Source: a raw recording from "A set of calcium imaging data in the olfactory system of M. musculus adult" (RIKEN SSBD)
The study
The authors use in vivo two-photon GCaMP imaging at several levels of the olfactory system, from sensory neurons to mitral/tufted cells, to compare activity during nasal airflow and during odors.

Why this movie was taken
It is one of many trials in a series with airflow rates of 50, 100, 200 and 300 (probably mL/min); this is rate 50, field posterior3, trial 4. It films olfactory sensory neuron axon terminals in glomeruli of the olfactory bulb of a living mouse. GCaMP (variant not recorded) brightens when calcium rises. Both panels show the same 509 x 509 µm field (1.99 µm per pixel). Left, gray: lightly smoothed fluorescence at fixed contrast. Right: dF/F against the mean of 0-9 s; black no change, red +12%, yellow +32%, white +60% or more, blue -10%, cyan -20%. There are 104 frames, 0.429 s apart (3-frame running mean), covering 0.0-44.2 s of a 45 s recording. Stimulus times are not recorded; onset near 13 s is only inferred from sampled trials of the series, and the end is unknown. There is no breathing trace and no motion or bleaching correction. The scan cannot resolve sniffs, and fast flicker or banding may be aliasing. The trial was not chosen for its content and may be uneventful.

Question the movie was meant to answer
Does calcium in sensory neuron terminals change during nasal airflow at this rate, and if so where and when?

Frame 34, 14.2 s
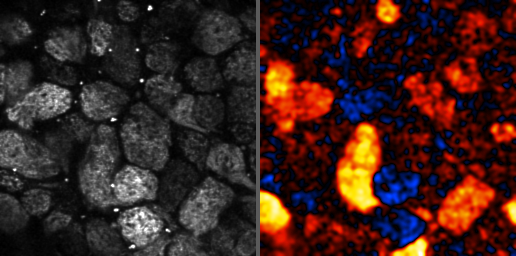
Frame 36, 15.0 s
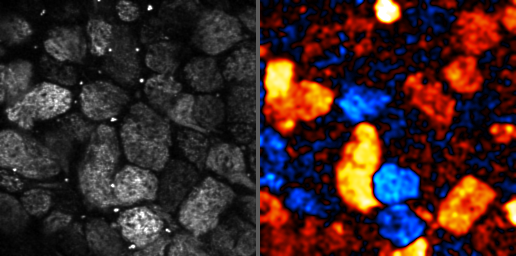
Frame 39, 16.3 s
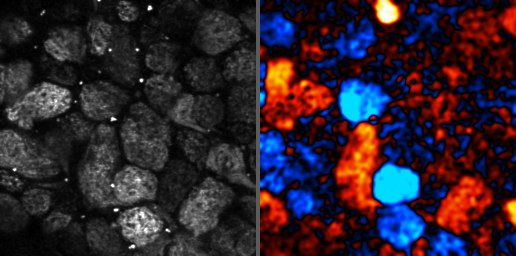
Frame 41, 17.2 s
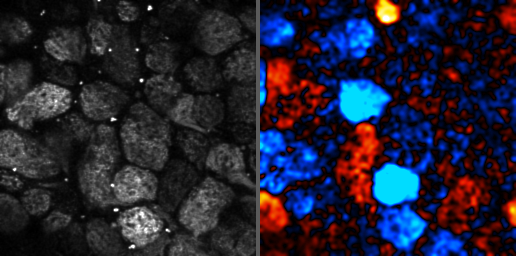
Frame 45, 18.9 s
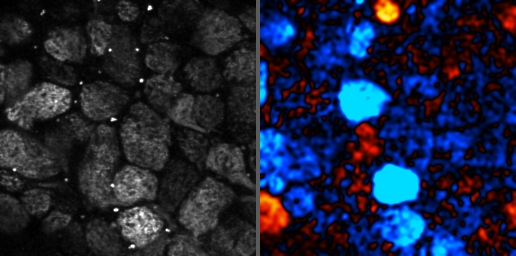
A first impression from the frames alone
Opposite responses across a shared border while another close neighbour is spared. Seen: the elongated glomerulus rises to about 35% while the upper bright one beside it falls, with a sharp border. The large central glomerulus next to both shows neither a clear rise nor the deep fall, only a faint loss shared with much of the field. Inference: distance-based lateral inhibition should have affected the central glomerulus too, so suppression seems to follow channel identity or resting firing. The central glomerulus could, however, lack the resting calcium needed to show a fall.

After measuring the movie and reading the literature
Airflow dims one smell cluster, spares its neighbour
When air flows gently through a mouse's nose, one smell-input cluster brightens, the cluster beside it dims, and a third cluster next to both hardly changes until the flow is faster; nearness to an active cluster does not predict which ones dim, but resting brightness partly does.

Cause is not tested here: there is no breathing trace, drug, receptor label or second focal plane. What follows is a measured pattern in one field of 31 glomeruli, with inferred reasons.

Each olfactory glomerulus gathers axons of sensory neurons sharing one receptor (established knowledge). At the lowest airflow the elongated glomerulus rises about 53% at 14-15 s and is near rest by 18 s. The bright one beside it begins to fall in the same seconds and is 38% down at 18-24 s. The sign flips within about 12 um. The large central one changes by +1% and then -7%, about 3 points beyond weakly responding glomeruli. All three rate-50 trials measured show this triad. 

Could processing have made it? Ratio images can exaggerate dim areas, but I measured the gray panel. Three-frame averaging blurs time, not borders; drift is at most 0.2 pixel. Gamma and offset affect percentages, not opposite signs. The brightness relation could partly reflect unknown background light or depth.

The reader inferred that suppression ignores distance. This holds: after allowing for brightness, distance is significant in 0 of 6 movies by centres and 0 of 18 tests by edge gaps. The bright neighbour falls 35-41% in 6 of 6 movies, whatever the elongated one does.

The reader's caveat, no calcium to lose, fails: the central glomerulus drops 12% at rate 200 and 22% at 300, beyond 7 of 7 weak controls both times. That also narrows 'spared' to low flow.

'Identity or resting firing' is not separated. For identity, falls left over after removing brightness repeat between rate-50 trials in 3 of 3 pairs (r 0.83-0.94). Against identity alone, brightness predicts the fall in 6 of 6 movies, and 4 of 7 glomeruli of similar brightness are as little affected as the central one, so it is not unusual. Also against, 11 of 16 never-excited glomeruli fall more at 300, and the identity pattern does not carry over significantly to 300 (r 0.37, p 0.12). Broad activity-scaled inhibition or field dimming could do that, though one deep faller (UL) does the reverse.

The best reading, about 60% and inferred, is a glomerulus-specific change of ongoing input with flow. The nearest paper opened describes uneven resting activity and reports variable airflow responses between glomeruli; another cites presynaptic inhibition as mainly within a glomerulus. What is left as new is the opposite-sign neighbours without distance dependence, and the flow-dependent fall. The probable source, Iwata et al. 2017, was unreadable and its Fig. 1D probably shows this field. A real, repeatable, fairly ordinary finding.

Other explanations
1. CE has no resting calcium to lose: excluded as stated (about 5%), since it falls in 2 of 2 higher-flow movies. Graded version, that dim glomeruli have less resting activity: contributes (about 60%) but incomplete, since 3 of 7 brightness-matched glomeruli fall more and residual falls repeat across trials.
2. Distance-graded presynaptic lateral inhibition: about 8% as main cause at rate 50. Null by two distance measures; at 50 the fall is deepest after EL's rise is over. Only one plane is visible, and n is 16-27 glomeruli per test, so a weak distance term is not excluded.
3. Distance-independent lateral or global inhibition (sparse selective wiring, or gain control scaling with total activity): about 20%; favoured by the 11 of 16 deepening at 300, opposed by UB's constant depth and UL's release.
4. Continuous flow disrupting breathing-driven input, or adaptation: a possible mechanism within the best explanation (about 40%); untested.
5. Odorant contaminants acting as agonist or inverse agonist: about 12%; untested.
6. Focus, blood absorption, bleaching: under 3% for EL and UB; may add to CE's loss at 300, where controls lose a median 9%.

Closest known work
Nearest opened: PMC13116878: a stable, uneven map of resting activity across glomeruli, lowered by plugging a nostril; it says earlier work (Carey 2009, Iwata 2017) saw airflow responses in about 50% of glomeruli, varying by glomerulus, and mentions odor-inhibited glomeruli. Same: glomerulus-specific resting and airflow-linked activity. Differs: mixed-cell FRET indicator, no flow series. Left as new: opposite-sign neighbours in one sensory-axon field, the measured lack of distance dependence, and a fall whose depth changes differently with flow in CE and UL.
PMC7335155 (opened): OSN terminals; says GABAB reduction is largely intraglomerular, citing McGann 2005. Same: speaks against lateral spread. Differs: odor mixtures.
PMC7378796 (opened): most OSN glomeruli lock to sniffing (90.2% anaesthetised). Differs: no continuous flow.
PMC7073388 (opened): OSN map study that set negative values to zero.
PMC6367436 (abstract only): lateral inhibition of mitral/tufted cells is sparse and unorganised.
PMC3027679 (abstract only): rat nasal flow rate reshapes bulbar odor response.

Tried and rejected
Pre-stimulus variance as predictor: not significant in any of 6 movies. Shared pre-stimulus fluctuation of UB and UL: inconsistent sign (-0.48 to +0.28). Distance-weighted excitation: no effect, p>=0.18 in 6 of 6. Raw distance trends: significant in 2 of 6 (100, 200), wrong direction for lateral inhibition, gone after brightness correction. Puncta as intensity control: clipped. Dropping the three deepest glomeruli keeps the brightness correlation in 6 of 6 (rho -0.47 to -0.72). My earlier use of F160 as a dim faller was withdrawn: it is itself briefly excited in the main movie (+14% early). Not opened: 50_3 and 100_2 (limit of five).

